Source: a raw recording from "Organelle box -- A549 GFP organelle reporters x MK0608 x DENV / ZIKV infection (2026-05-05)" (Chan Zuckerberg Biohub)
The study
Live A549 human lung adenocarcinoma cells carry one GFP organelle marker and one mCherry virus reporter. Wells combine no infection, dengue or Zika virus with the replication inhibitor MK-0608 or its solvent DMSO.

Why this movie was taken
It is one of 16 fields from well E2, uninfected with DMSO vehicle, a control for the MK-0608 and Zika wells. Nobody chose it for what it shows; fields of a well may overlap and are not independent replicates. Top left: GFP-SEC61B, marking endoplasmic reticulum (maximum projection, perhaps not the full cell depth). Top right: label-free phase, one plane. Bottom left: mCherry pAL17, a Zika translocation sensor; from general knowledge, such sensors are anchored in the endoplasmic reticulum and move into the nucleus once cut by the viral protease. Bottom right: merge, GFP green, mCherry magenta. Spinning-disk confocal, 0.353 µm per pixel, four frames at 0, 6, 12 and 18 h after the first. Cells can move, divide or detach unseen between frames. Fluorescence has gamma 0.7 and fixed contrast; bright parts can saturate. No bleaching, drift or focus correction was added.

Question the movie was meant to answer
Without virus or drug, how do the cells, their endoplasmic reticulum marker and the reporter look over 18 h, and does anything change?

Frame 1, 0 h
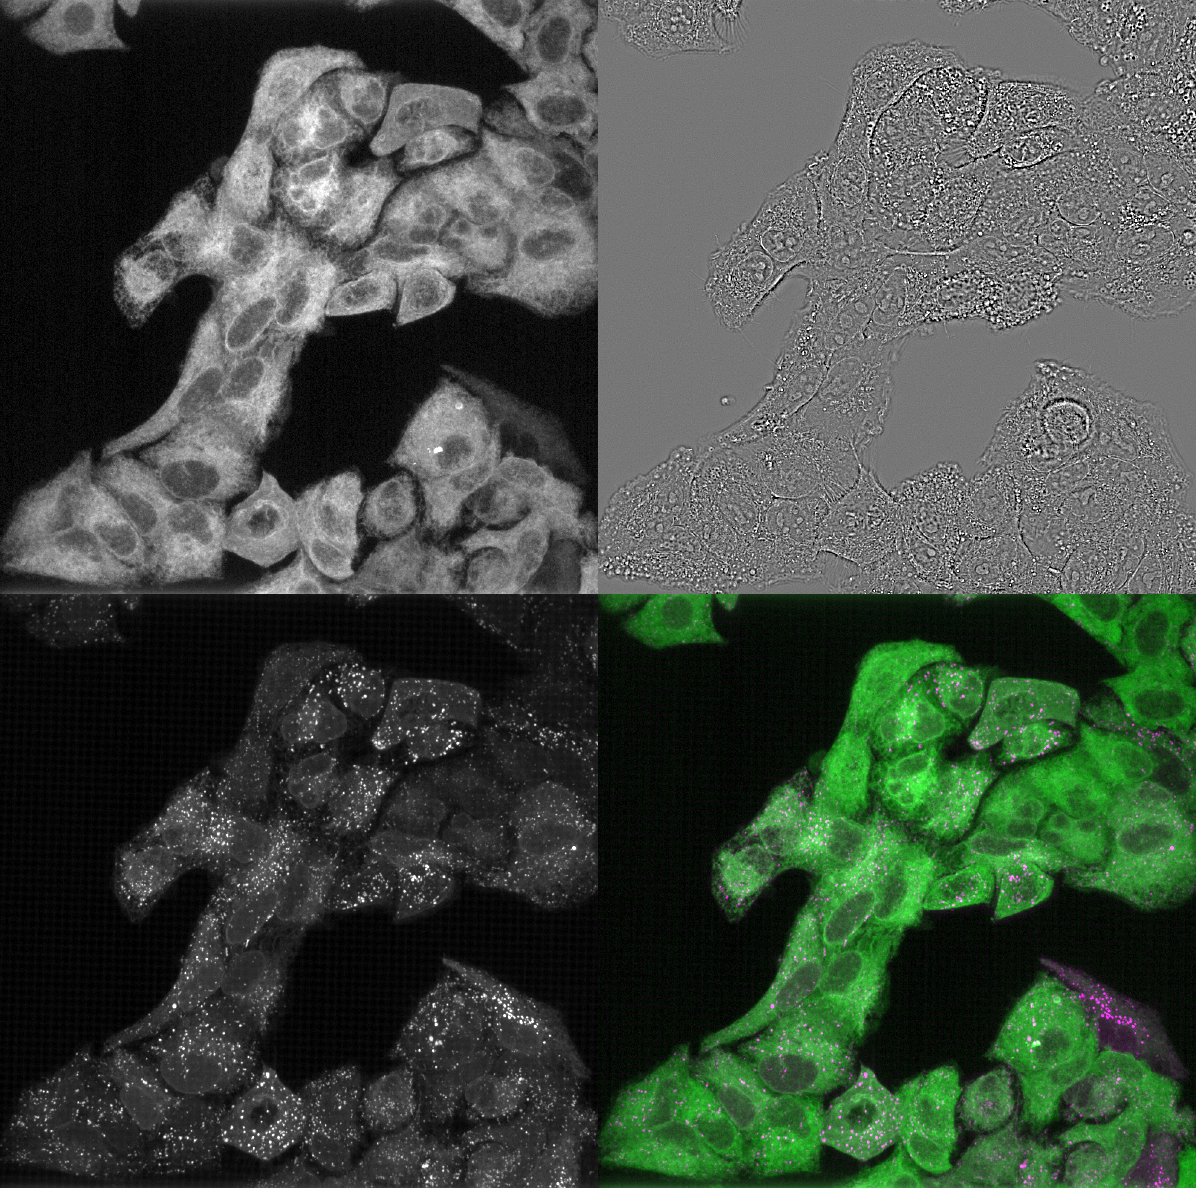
These A549 cells are lung epithelial cancer cells growing as cohesive islands with open substrate around them, where edge cells can spread and migrate. SEC61B is a small subunit of the channel that feeds new proteins into the endoplasmic reticulum, so its GFP tag traces that membrane: a dense cytoplasmic network continuous with the nuclear envelope, which rims the darker nuclei. The pAL17 sensor should stay tethered to this membrane until Zika's protease cuts it, freeing mCherry to enter the nucleus; a similar ER-anchored sensor works this way for dengue (PMC9640912). With neither virus nor drug, the well shows how much the cells and the sensor vary on their own.

The culture looks attached and well spread, with granular cytoplasm and visible nucleoli in phase; in the upper island two cells carry rings of nuclear lobes. The sensor is weak over the cytoplasm, rims many nuclei and also gives a faint haze over most of them, about as bright as the surrounding cytoplasm, perhaps from membrane above or below. Uncut sensor therefore does not mean a black nucleus. It also forms many bright cytoplasmic puncta, so puncta alone cannot signify infection; they are probably lysosomes holding acid-resistant mCherry, or sensor aggregates. Expression is uneven: one edge cell and another near the lower border carry sensor but little GFP-SEC61B, while the edge cell's neighbour has GFP-bright clumps and a round body in phase, perhaps a vacuole or an overlying rounded cell.

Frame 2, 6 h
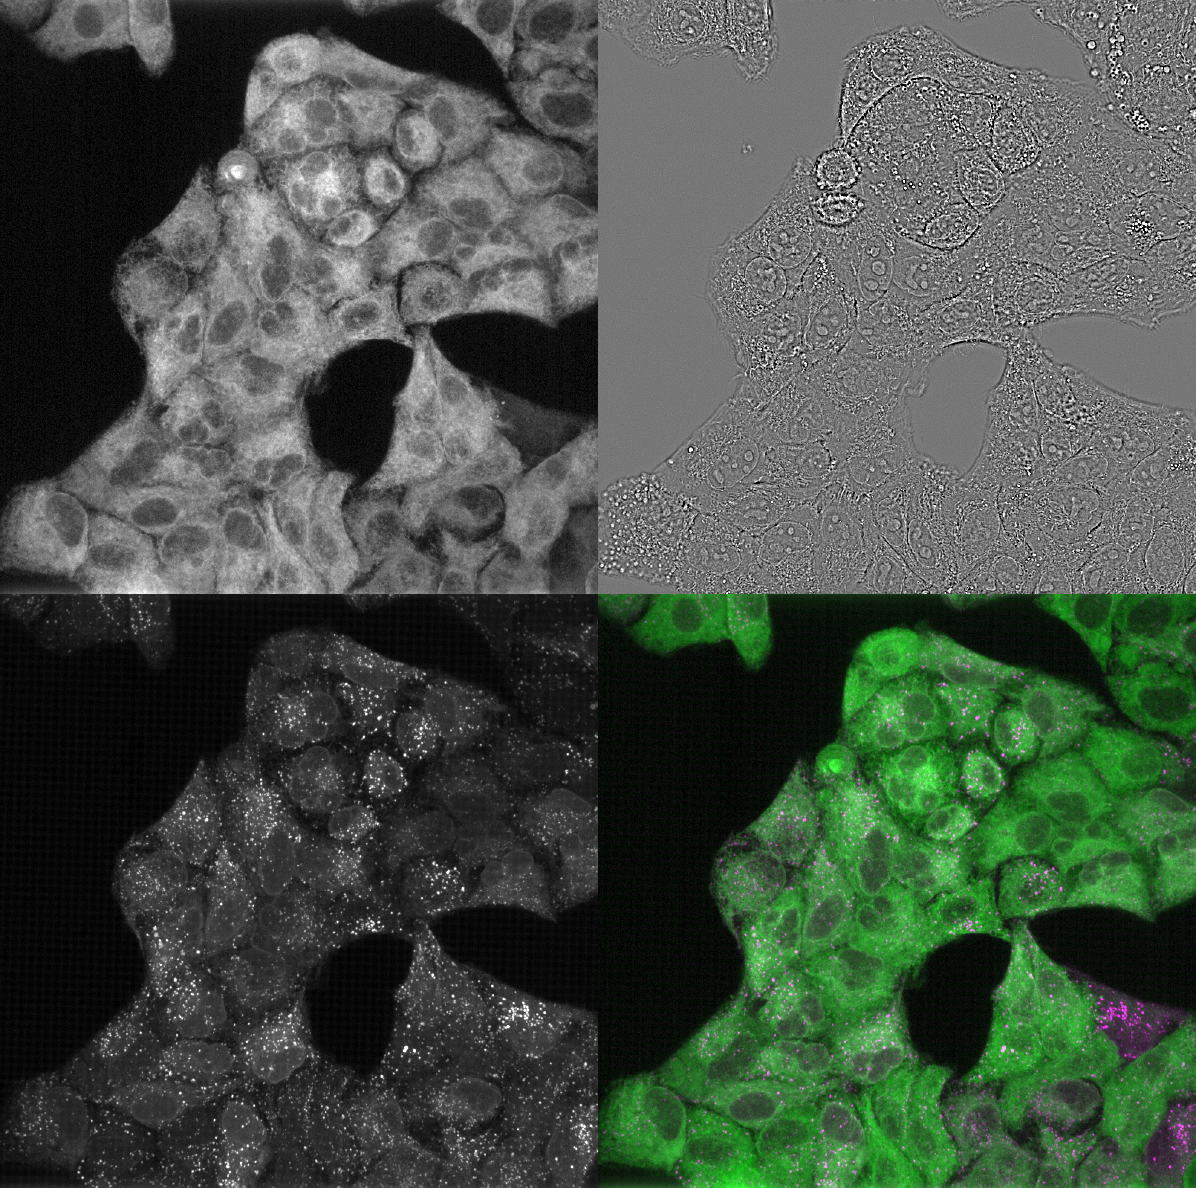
The islands are closing ranks, as epithelial cells do when edge cells spread into free space and adhere where they meet. The narrow central bridge has broadened, the left-hand bay has filled, and cells on the far side of the central gap now touch the upper island beside the bridge, enclosing a patch of bare substrate of roughly 1,000 µm². Migration clearly contributes; division may too, since more nuclei crowd the bridge, but no mitosis is certain. Several nuclei there look lobed or multiple, like the two lobed cells that persist in the upper island, perhaps from faulty or recent division, or aneuploidy common in this cancer line. Two rounded bodies at the left edge, one holding a GFP-bright clump and the other GFP-dim with a bar-like density in phase, could be dividing, dying or loosely attached cells.

GFP-SEC61B still forms a continuous network, and sensor puncta persist. The low-GFP edge cell keeps its puncta, while the round body in its neighbour's area is gone. Sensor haze still overlies many nuclei at about the level of their cytoplasm, and none fills strongly, so six hours of spreading has not changed where the sensor sits.

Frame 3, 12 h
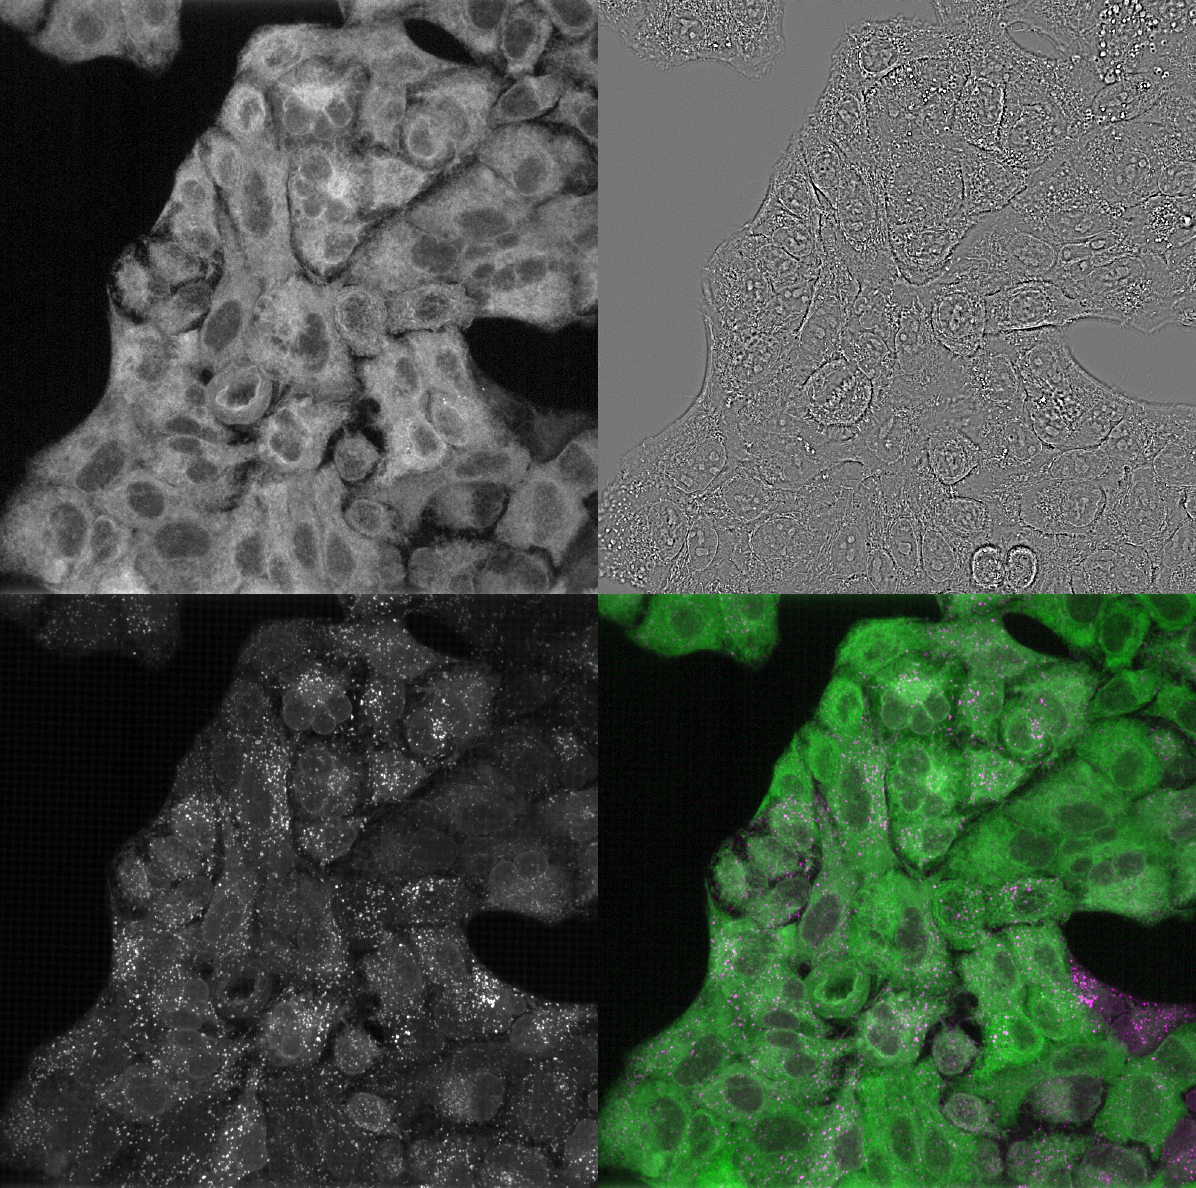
The sheet is now sealing itself and proliferating. Edge cells have closed the enclosed patch of bare substrate and continue to narrow the gap on the right, while the upper islands have joined around a small remaining opening. Migration and spreading probably did most of this, but division is now visible. In the central bridge, a rounded cell carries a bar-like chromosome plate in phase, and GFP-SEC61B forms a ring around a central zone that also lacks sensor. This fits metaphase, when the spindle lies in a zone largely free of ER and other membranes (PMC9066052). A refractile pair near the lower edge could be new daughters, though dying cells are possible.

The two rounded bodies at the left edge have gone, either spread or detached. Two cells of the upper island still hold clustered nuclear lobes, as they have since the start, so multinucleation or stable lobing is likelier than recent division there. At the right-hand gap the low-GFP cytoplasm is now split by a boundary into two neighbouring cells, each with its own sensor puncta; the edge cell may have divided, or a second low-GFP cell may have moved in. The sensor over one of their nuclei is somewhat above its cytoplasm, a sign that background varies between cells. Elsewhere the ER network remains continuous and no nucleus fills strongly with sensor, so growth and crowding alone do not mimic the infection readout.

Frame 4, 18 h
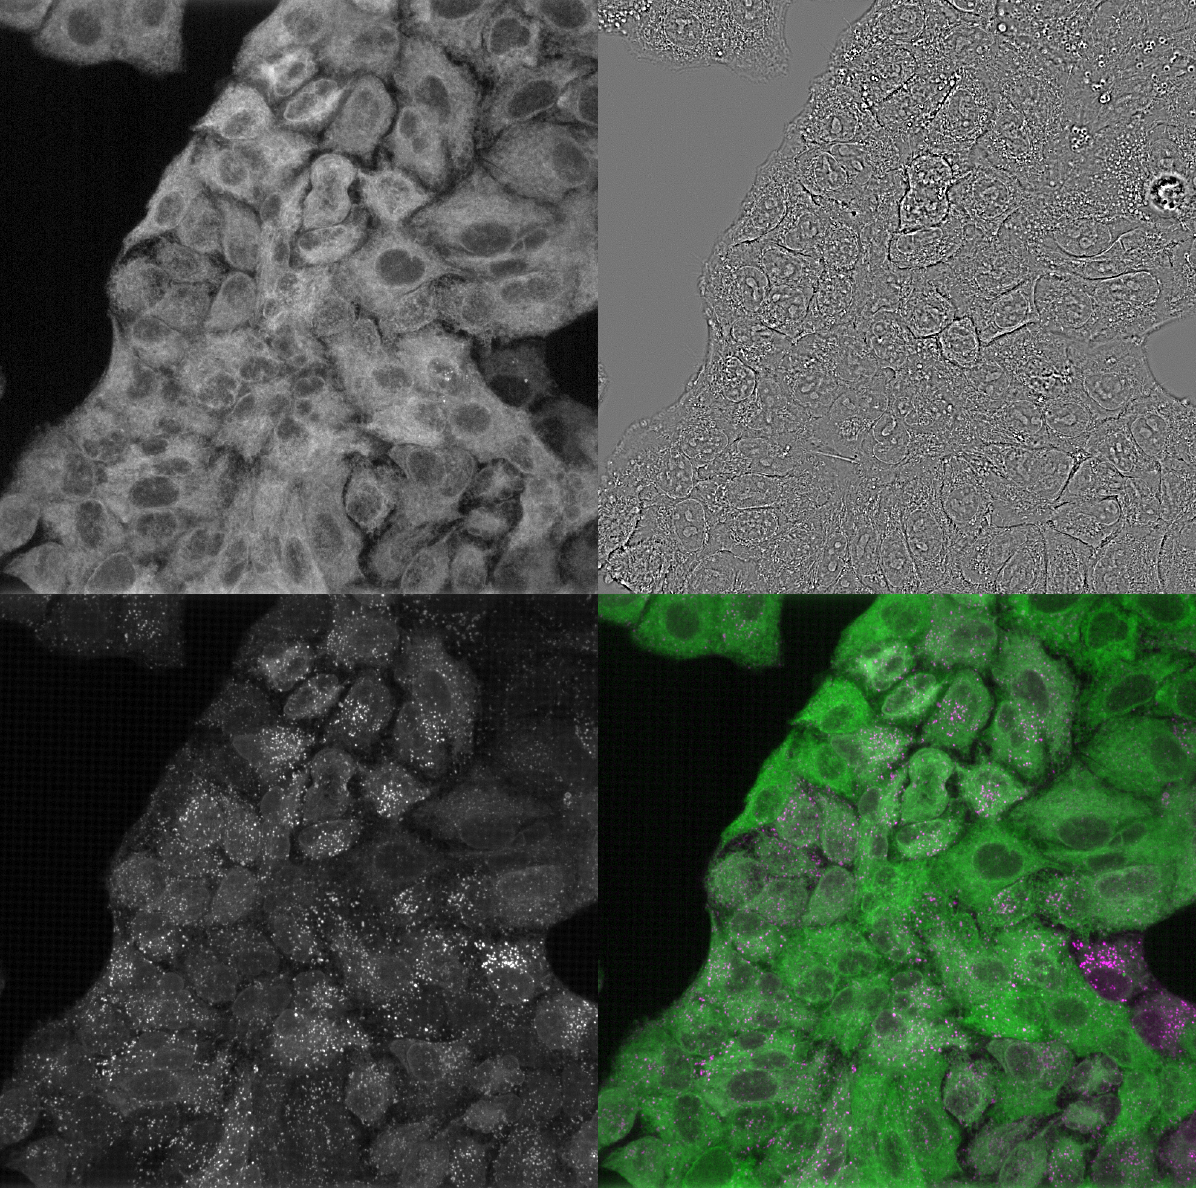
The sheet is still spreading on all its free edges and is becoming more crowded. The small upper opening is gone and the right-hand gap has shrunk to a notch, from roughly 1,060 to 410 µm² within the field. The outer left margin has advanced too, above and below a central bulge that stays put, by about 5 µm on average, so the rim of the right-hand gap, which moved nearly 30 µm, was simply faster. The metaphase cell and refractile pair are no longer recognisable; small, closely packed nuclei near the former metaphase site may include its progeny, but six hours breaks lineage. A waisted cell, close to where a lobed cell lay, could be in cytokinesis, though its phase is unproven. The clustered lobed nuclei of the upper island have given way to compact cells with mostly single nuclei, so those cells have divided, moved or been lost, and lobing may not be permanent. A strongly refractile round body with little GFP has appeared at the right, probably a dead or detached cell.

GFP-SEC61B still outlines intact ER. At the right-hand notch, the two low-GFP cells have moved further apart; both have diffuse sensor over the nucleus at about the level of their cytoplasm. With no widespread nuclear filling over 18 h, this control mainly shows growth, rearrangement and persistent puncta.

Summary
A549 cells behave as a cohesive epithelium: edge cells spread into free substrate and adhere where they meet, while division adds cells. Cell cover rises from about 64 to 84% of the field. At 0 h the islands flank a narrow bridge and wide gaps. By 6 h the bridge has broadened and surrounded a bare patch, which is closed by 12 h. By 18 h the small upper opening has also closed and the right-hand gap is a notch. The outer left margin advances more slowly, about 4 to 6 µm per interval on average, and continues to the end apart from one static bulge. A probable metaphase cell at 12 h, with a chromosome plate in phase and GFP-SEC61B kept out of its centre, shows that some cells are cycling. Migration probably did most of the closing, but six-hour steps cannot separate it from division.

SEC61B outlines a cytoplasmic network and nuclear envelopes throughout. The pAL17 sensor stays as weak cytoplasmic and perinuclear signal, a faint haze over most nuclei and many puncta, consistent with uncut sensor held on ER membrane. The puncta may be lysosomal, since mCherry-type proteins resist acid and lysosomal proteases (PMC10085801), or aggregated sensor.

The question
Without virus or drug, the sheet becomes more confluent and crowded, the ER marker keeps its overall pattern apart from mitotic rearrangement, and the sensor shows no widespread nuclear accumulation. Typical GFP-SEC61B signal falls by about a tenth and sensor puncta per cell area by about a quarter; two other fields of the well drift the same way, and bleaching, focus or crowding could each contribute. Puncta at 0 h and every later time mean puncta alone are not an infection sign. Sensor over nuclei is typically around 0.8 of its surroundings, roughly equal to or slightly above cytoplasm in a few cells.

The movie answers partly: it describes one field at four times. A Zika-infected field from the same experiment shows that the sensor can respond: by 12 to 18 h over a third of measurable nuclei were at least 1.5 times brighter than their surroundings, and GFP-SEC61B gathered into bright clumps beside nuclei. No measured nucleus here, in two sister fields or in one drug-only field reached that level. Without an untreated well, DMSO's own effect cannot be isolated.

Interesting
First, two cells of the upper island carry clustered nuclear lobes at 0, 6 and 12 h, and at 12 h these surround a bright patch of GFP-SEC61B and sensor puncta. These could be multinucleate cells or lobed nuclei arranged around a centrosome after faulty division. I am moderately sure of the arrangement, but not of its cause or its fate by 18 h, when compact cells and a waisted, possibly dividing cell occupy the area. Imaging DNA, membrane and centrosomes every few minutes would test this.

Second, a few cells carry sensor puncta but little GFP-SEC61B: one at the right-hand gap at 0 and 6 h and two there by 12 h, with others near the lower border. Variable transgene expression or silencing is likely; the pair could be sisters, but a neighbour may have moved in. Tracking, sorting and measuring SEC61B-GFP transcript would help, as would checking endogenous ER proteins.

Third, internal gaps close faster than the left margin advances, although the right-hand gap runs out of view. In other epithelia, edge curvature decides between crawling at convex edges and purse-string closure at concave ones, and even reshapes the ER there (PMC12527913). Contact geometry, local crowding or contractile cables could contribute here; confidence is low from one field. Frequent imaging of labelled actin, with myosin or proliferation inhibited, would separate these.

